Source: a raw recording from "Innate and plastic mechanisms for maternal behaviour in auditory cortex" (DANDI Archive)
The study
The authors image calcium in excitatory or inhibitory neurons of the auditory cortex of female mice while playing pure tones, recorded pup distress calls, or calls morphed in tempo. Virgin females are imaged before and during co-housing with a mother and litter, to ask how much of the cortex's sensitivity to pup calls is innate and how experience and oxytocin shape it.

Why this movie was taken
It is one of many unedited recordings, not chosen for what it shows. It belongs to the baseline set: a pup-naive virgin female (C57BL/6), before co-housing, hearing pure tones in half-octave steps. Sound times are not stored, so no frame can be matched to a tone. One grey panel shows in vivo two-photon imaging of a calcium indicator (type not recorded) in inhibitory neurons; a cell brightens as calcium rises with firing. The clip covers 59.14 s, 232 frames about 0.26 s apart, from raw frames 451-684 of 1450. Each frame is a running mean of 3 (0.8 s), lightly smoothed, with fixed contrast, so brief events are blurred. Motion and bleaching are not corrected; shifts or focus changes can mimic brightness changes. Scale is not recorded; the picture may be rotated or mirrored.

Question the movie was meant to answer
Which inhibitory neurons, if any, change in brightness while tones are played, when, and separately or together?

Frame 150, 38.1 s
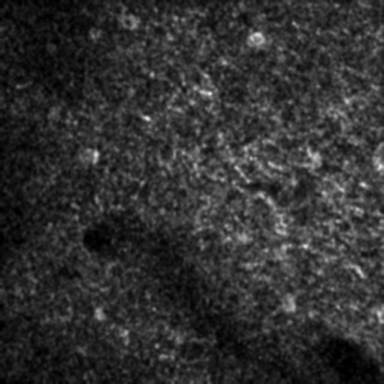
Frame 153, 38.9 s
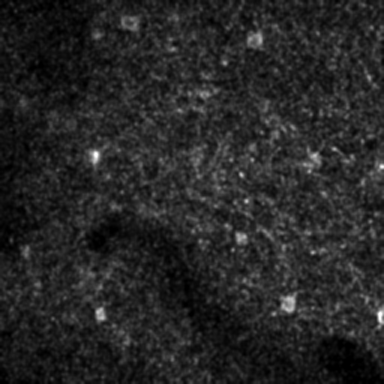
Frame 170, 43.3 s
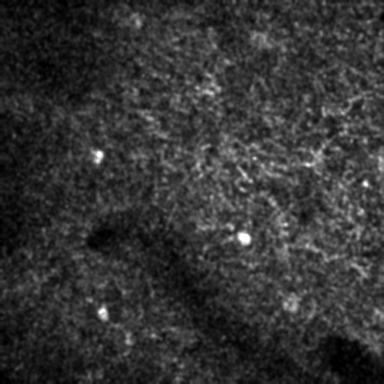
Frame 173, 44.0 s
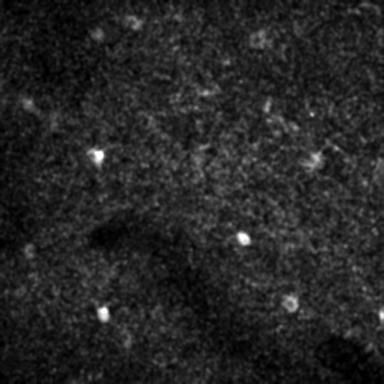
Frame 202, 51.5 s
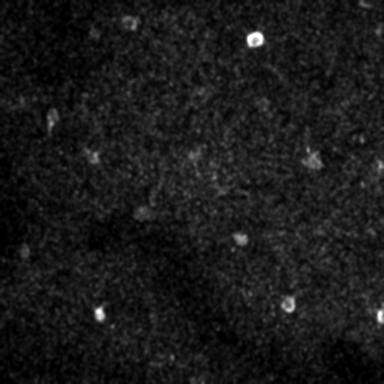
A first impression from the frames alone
Similar section just before and during the 43 s flare: a natural test of calcium against depth. Seen: at 42.2 s the branched cell already has a narrow star-like soma with faint long dendrites running from it, and the surroundings are dark. At 43.3 s the same arrangement is visible but dendrites and diffuse neuropil are much brighter. The 3-frame mean at 42.2 s should not include the 42.9 s onset. Inference: the plane had nearly reached this level before the flare, so depth alone does not easily give the brightness, and a real calcium rise in fine neurites is favoured. A small remaining depth difference is possible, because other threads also appear.

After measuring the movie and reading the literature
Tone-timed glow in inhibitory-cell fibres, probably not depth
The web of fine fibres around inhibitory nerve cells briefly glows up to about twice as bright, always on a 5.1-second beat that two other pure-tone recordings share, so the flash at 43 s is probably a response to a tone, although the two frames first offered as proof cannot show that the depth stayed the same.

Between the somata of labelled inhibitory neurons lies a mesh of fine processes. At 43 s this mesh nearly doubles in brightness and threads stand out, among them two long neurites of a branched cell. The first reader proposed that the frame one second earlier shows nearly the same section, so the brightness favours calcium over depth.

What could not be tested comes first: there is no z-stack, structural channel, unaveraged frame or sound time. The brightness change is real, 422 to 774, and frame 166 precedes its onset even when the 3-frame mean is undone. But the pair is no natural test. Its soma similarity, 0.856, is exactly what brightness alone would give, so it neither shows nor excludes a depth change. The field jumps 2.4 pixels sideways, and the dendrites said to be visible beforehand do not stand out from displaced-line controls.

The broader conclusion rests on timing. All 8 large flares in this movie lie on a 5.14 s grid; 8 of 12 slots have one. Counted in raw frames they rise at multiples of 20, as in 2 of the 3 other pure-tone movies, one from a second mouse. Slots against off-slot times give 7 of 11 vs 3 of 44 here, and 8 of 11 vs 2 of 44 and 5 of 11 vs 1 of 44 in the replicates. A third mouse and two pup-call movies do not show it. That the grid is the tone schedule is inferred.

Depth is a poor explanation, though not an excluded one. In 8 of 8 flares soma shapes change no more than brightness alone predicts. Shifts without flares leave neuropil dark, and a flare of similar size at 38 s has no jump. Quiet frames with similar soma shapes are 1.25-1.69 times dimmer in 17 of 33 flare frames, but for only 2 of 8 peaks, and averaging could help the others. Against calcium alone, rise and jump correlate at 0.45 in this movie, though not in the replicates.

Somata seldom join in: 2 of 64 soma-flare cases rise and 12 fall. The falls could be an over-bright surround or a slight section change. The area over the vessel also rises 1.65-fold, so out-of-focus processes contribute, and the share of in-plane inhibitory neurites is unknown.

Stimulus-driven neuropil is known in visual cortex (PMC5519560), and interneuron-restricted neuropil bursts in striatum (PMC6338468). The source paper could not be opened. What remains is a tone-timed case in an inhibitory-labelled auditory field, useful mainly as a caution when reading somatic responses.

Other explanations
1. Depth or lateral shift alone makes the flare: about 6%. For: a 2.4 px jump at 43 s, lower soma similarity at flare slots, 12 of 64 somata dimmer. Against: equal flare at 38 s without a jump, shifts without flares (NV41 up to 4.7 px), quiet frames with similar soma shapes.
2. Sound-locked movement as a minor addition: about 35%. For: y-shift averages +0.23 px just after the slot; rise-jump correlation 0.45. Against: mean speed not raised at slot phases; correlations 0.01 and -0.46 in the replicates.
3. Gain change or added light: about 2%. Against: large vessel shadow 84 -> 93 while neuropil goes 431 -> 806; top soma 1243 -> 1219.
4. Noise, splicing, bleaching or the 3-frame mean: under 1%. The mean widens events but cannot make a shared 20-frame clock.
5. A large share from out-of-focus or other processes rather than in-plane interneuron neurites: about 35%. For: over the vessel shadow the signal rises 1.65-fold and in-plane somata do not rise. Against: sharp threads brighten too.

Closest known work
Nearest opened: PMC5519560 (passages read): two-photon imaging in V1; visually driven neuropil responses are strong, more reliable than neighbouring somata and spatially broad. Same: stimulus-timed, field-wide neuropil rise with less somatic change. Differs: vision, V1, not limited to inhibitory cells. Left as new: only tone-timed neuropil in an inhibitory-labelled auditory field.
PMC6338468 (passages read): GCaMP6s only in striatal cholinergic interneurons; synchronous neuropil bursts attributed mainly to back-propagating spikes. Differs: striatum, microendoscope, no tones.
PMC7269667 (passages read): neuropil contamination changes tone tuning of auditory cortex cells; treated as contamination.
PMC7318612 (passages read): z-motion gives intensity changes in small structures; separated with a blood-vessel marker, absent here.
PMC5876454 (not opened, abstract): sound-evoked imaging of A1 principal, PV and SST neurons.
PMC8387235 (opened): only cites the source paper.

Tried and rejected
- Frames 166 vs 170 as depth-matched: cannot be used.
- My own first reading that the section demonstrably changes at 43 s: withdrawn, because the fair control includes the observed value.
- Matched-pair ratios as a strong proof: weakened. The cut-offs (>=500 vs <430) force a ratio above 1.16, most matches are on the flanks of flares, and the running mean mixes dark and bright frames there. Undoing the mean left soma patches too noisy to match.
- Dendrite paths were traced on frames of this flare, so its contrast is favoured; six of the other seven flares gave 288-450 on both neurites, and the last 255 and 285.
- Lateral shift as the sole cause, gain change, light leak: rejected.
- Grid in pup-call movies and NV41: not found.

